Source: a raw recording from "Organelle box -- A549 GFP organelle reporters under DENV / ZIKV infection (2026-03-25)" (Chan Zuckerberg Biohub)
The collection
Live A549 human lung adenocarcinoma cells, each well carrying one GFP-tagged organelle marker, were imaged in 3D every 6 h on a spinning-disk confocal in two uninfected wells, a Dengue-virus well and a Zika-virus well. The archive sets out to record organelle markers and label-free phase together under these conditions. Nobody picked this field for what it shows, so it may be uneventful.
This movie: one field of well C3, to which Dengue virus was added; the dose is not given. Left, GFP-tagged ACTB (marker for the actin cytoskeleton), a maximum projection that may not span the cells' whole depth, shown with gamma 0.7; the brightest parts can saturate. Right, label-free phase, one plane. Four frames, at 0, 6, 12 and 18 h after the first frame; filming began a few hours after virus addition, exact delay not stated. 0.353 µm per pixel. No channel reports which cells are infected. Cells can move, divide or detach unseen between frames. Contrast is fixed; bleaching, drift and focus are not corrected. Other fields of this well may overlap and are not independent replicates.

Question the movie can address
Do the GFP-ACTB signal, cell shape and cell number in this Dengue-exposed field change over 18 h, and do they differ from uninfected fields?

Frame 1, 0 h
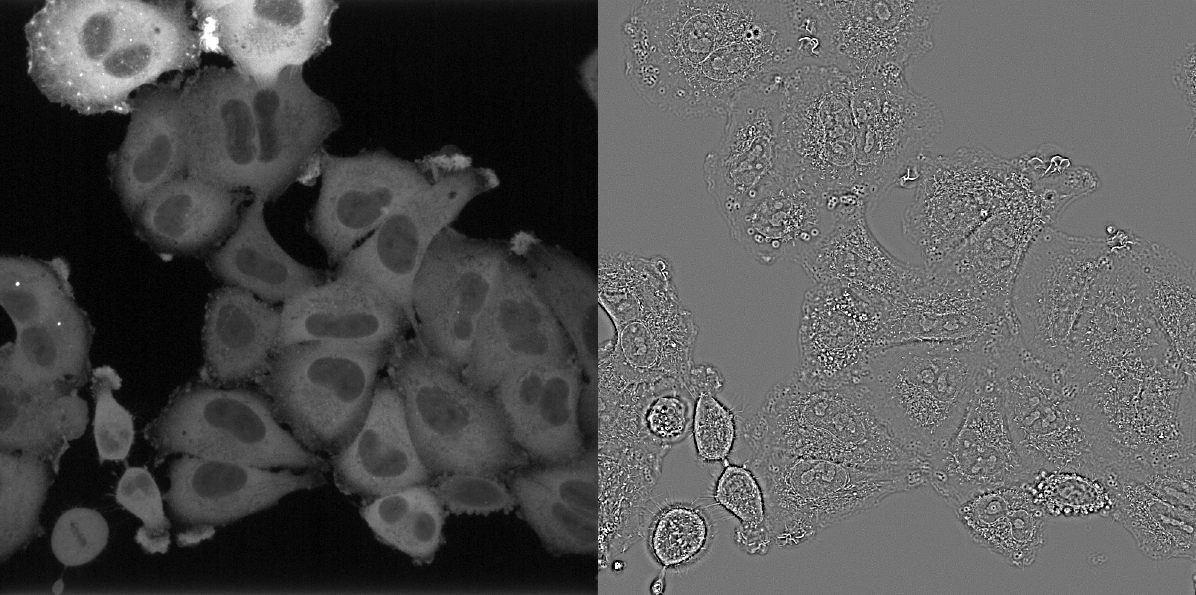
These A549 lung carcinoma cells carry GFP-tagged β-actin, which cycles between a soluble monomer pool and filaments. The filaments form the cell cortex, stress fibres and the ruffles that push the edge forward. Dengue virus is known to enter by endocytosis and replicate on ER-derived membranes over roughly a day, and actin remodelling has been reported in other infected cells. The movie asks whether actin, cell shape or cell number changes over 18 h, but nothing here marks infected cells, and judging a virus effect needs the uninfected fields.

At this point the culture looks healthy and proliferating. Most cells are flat and spread in a loose epithelial island with open space to migrate into. Much of the ACTB signal is diffuse in the cytoplasm and low in nuclei, suggesting a large soluble pool, while brighter ruffles and small protrusions at free edges show local assembly. One rounded cell at lower left is in metaphase, its chromosome plate excluding GFP-ACTB. Nearby, two narrow cells joined by a thin bridge, with ruffles at their far ends, are probably daughters finishing cytokinesis. Two cells at the top are far brighter, one with two nuclei and scattered puncta; this probably reflects uneven reporter expression, and the puncta could be actin patches or aggregates.

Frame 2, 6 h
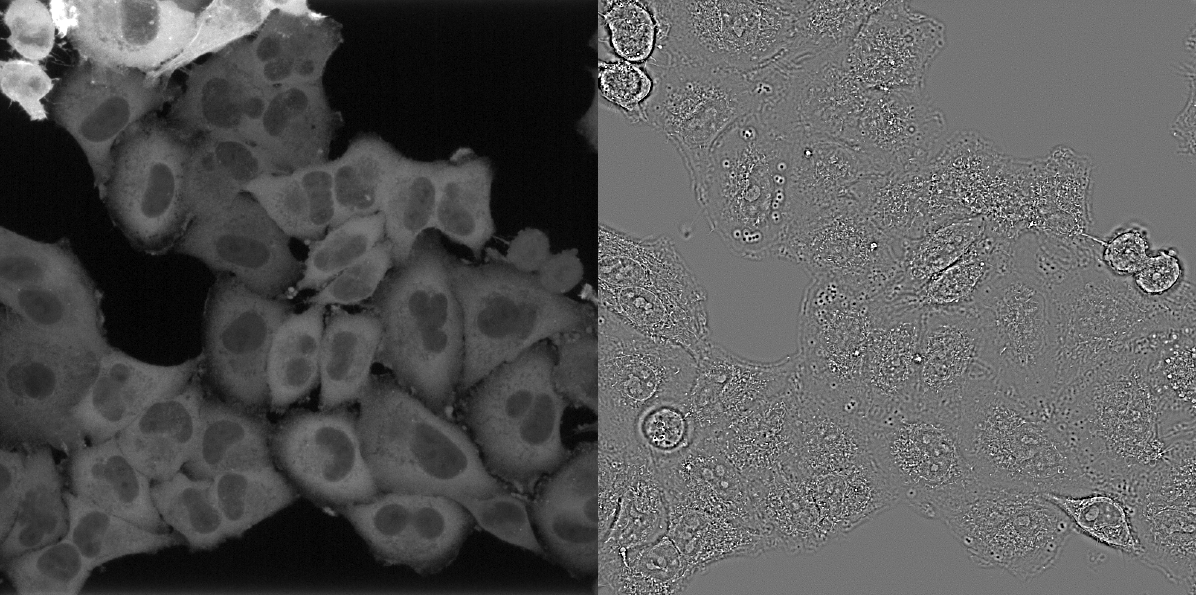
The culture is still growing and closing up, with no sign of the population collapsing. Cells now cover about 72% of the field, up from 62%, and the island has joined the left-hand group across the lower gap. The metaphase cell and the bridged pair are no longer recognisable; flat cells occupy their places, consistent with mitotic exit and respreading, though 6 h is too long to follow identities. Compact, equally bright neighbours in the centre are probably recent daughters, as may be the two bright, rounded cells at upper left.

A phase-dense rounded pair at the right edge could be dividing or dying; their weak GFP does not decide it, since rounded cells may rise beyond the projected depth. A single granular sphere among the left-hand cells was already there at 0 h and now gives no matching GFP. Staying round for 6 h suits a dying or loosely attached cell better than mitosis.

Most ACTB remains diffuse and low in nuclei. Conspicuous ruffles are fewer at free edges, perhaps because contacts now limit protrusion, and a very bright upper cell shows fibre-like bundles, suggesting contractile filaments. Nothing here is specific to Dengue; this could equally be normal growth.

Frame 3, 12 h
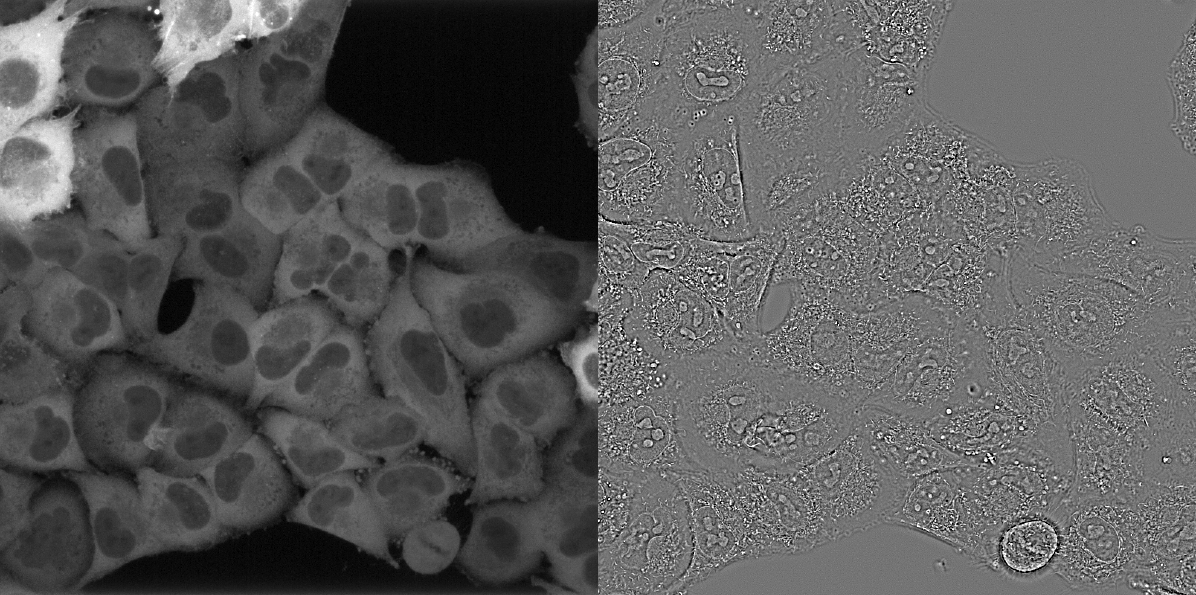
The cells have nearly closed the gap on the left by spreading and moving together, leaving an oval hole about 21 by 11 µm; they now cover about 82% of the field. ACTB at its rim is no brighter than in the cytoplasm behind it, so crawling and spreading probably did most of the closing, rather than a contractile purse-string. The two bright rounded cells at upper left now appear flat and spread, which fits daughters re-adhering after mitosis. A rounded cell at the lower edge with a band across its middle is probably in metaphase, so division seems to continue. The rounded pair at the right and the granular sphere on the left are gone; they may have respread or detached.

The main new change is beside the nuclei. In about ten cells a rounded zone, some 10-20% poorer in ACTB than the surrounding cytoplasm, sits against or within the curve of the nucleus; such zones were almost absent at 0 h and seen in a few cells at 6 h. ACTB is otherwise diffuse, with coarse fibres in the very bright top cell. Zika and Dengue viruses gather ER into large perinuclear replication compartments, in Zika-infected cells mainly from about 16 h (PMC10754076), so these zones could be viral. A Golgi or centrosome region could look the same. Lobed nuclei are also common in uninfected fields of this archive; zones are present there too, but by eye fewer and fainter.

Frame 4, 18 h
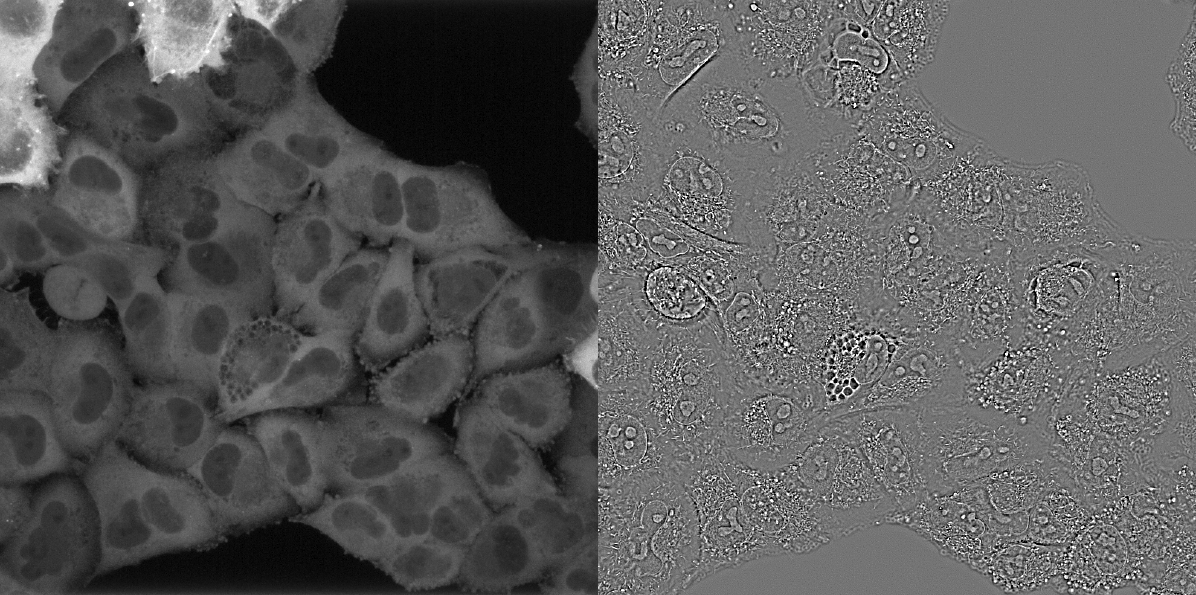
The population is still intact and dividing, but a few cells now show a new kind of change. The cell sheet has sealed the oval hole. Beside it a cell has rounded up with a thin ACTB-poor band across its middle, probably a metaphase plate, and thin strands crossing the new gaps around it look like retraction fibres. The lower-edge mitotic cell has gone, and flat cells reach further into the gap there, consistent with division and respreading.

One central cell has packed a crescent around its nuclear region with round compartments, roughly 1.5-3 µm across, that exclude ACTB and stand out sharply in phase. A cell near the top differs: its sharply outlined kidney-shaped nucleus wraps a granular zone, with a few small vacuoles outside the nucleus and a broad ACTB-poor compartment nearby. A third, on the right, has ACTB-poor crescents between its central organelle mass and a bright rim. Swollen ER, endosomes or macropinosomes could each produce vacuoles. Vacuolation with ER remodelling is known in Zika-infected cells (PMC7508361), and cells with vacuoles or similar crescents appear in this archive's Zika well; three uninfected fields show none this extensive. A viral cause is therefore possible, but stressed uninfected cells can vacuolate too.

Elsewhere ACTB remains mostly diffuse, with no general actin collapse. Some right-hand cells are compact with spiky margins, perhaps from crowding or partial retraction; similar cells occur uninfected. The movie therefore shows growth and isolated vacuolation; attributing the latter to Dengue needs an infection marker.

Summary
In these A549 cells, GFP-ACTB reports soluble actin and filaments, which together support spreading, cell contacts and mitotic rounding. At 0 h a loose island had open margins with scattered ruffles, one metaphase cell, and a bridged pair probably finishing cytokinesis. By 6 h more cells occupied the field, compact neighbours suggested recent divisions, and the island had joined the left-hand group. By 12 h the left gap was a small oval hole without a bright actin rim, consistent with closure by crawling and spreading; it was sealed by 18 h. Probable metaphase cells at 12 and 18 h indicate that division continued. Most ACTB stayed diffuse and low in nuclei, while a very bright upper cell showed coarse fibres at 6 and 12 h. Rounded, slightly ACTB-poor zones appeared beside many nuclei, rare at 0 h and in about ten cells at 12 h. At 18 h one cell was packed with vacuoles and two others had ACTB-poor compartments around their central region. Dengue could contribute to these late changes, but infection is not marked.

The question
The movie answers the question partly. Cell number rises: by eye, from just over 30 nuclei at 0 h to about 50 at 18 h, while covered area goes from 62% to 72, 82 and 83%. Division probably contributes, but so may migration into the field, and unseen losses are possible. Shape changes from an open island to a more continuous sheet, mainly between 0 and 12 h. ACTB shows fewer conspicuous edge ruffles after 0 h but no general collapse; small intensity changes cannot be judged because bleaching and focus are uncorrected. Three uninfected fields also fill in over 18 h (42 to 64%, 36 to 80% and 65 to 81%), with diffuse ACTB, dividing cells, lobed nuclei and some compact, spiky cells, so growth, closure and those shapes are not Dengue-specific. Zones beside nuclei look commoner here and in a second field of the Dengue well than in the uninfected fields, and extensive vacuolation is absent from those three. These comparisons are by eye, not blind, and cover few wells, so they suggest a difference without establishing one.

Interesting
1. At 18 h one cell holds many round, ACTB-excluding, phase-distinct compartments of about 1.5-3 µm, absent from the same area at 12 h; two others have ACTB-poor pockets or crescents. They could be swollen ER, endosomes or macropinosomes, through infection or stress. Vacuolated cells and similar crescents occur in the Zika well, which favours a viral link without proving it. Staining for dengue NS3 or double-stranded RNA, with ER and endosome markers, would test this.

2. Lobed nuclei are a shared A549 trait, present at 0 h and in uninfected fields. The rounded zones that nuclei curve around are different: they become common by 12 h and look rarer and fainter without virus. They could be viral ER compartments, which other work places beside the nucleus (PMC10754076), or Golgi and centrosome regions displaced by crowding. I am fairly confident that they increase, not of the cause. Blind scoring in both conditions, with ER, Golgi and viral staining, would separate these.

3. The oval hole, about 21 by 11 µm at 12 h, had no ACTB enrichment at its rim, so crawling probably dominated. Confidence is moderate, since a transient cable could fall between frames. Imaging every few minutes, with Arp2/3 or myosin II inhibition, would test it.

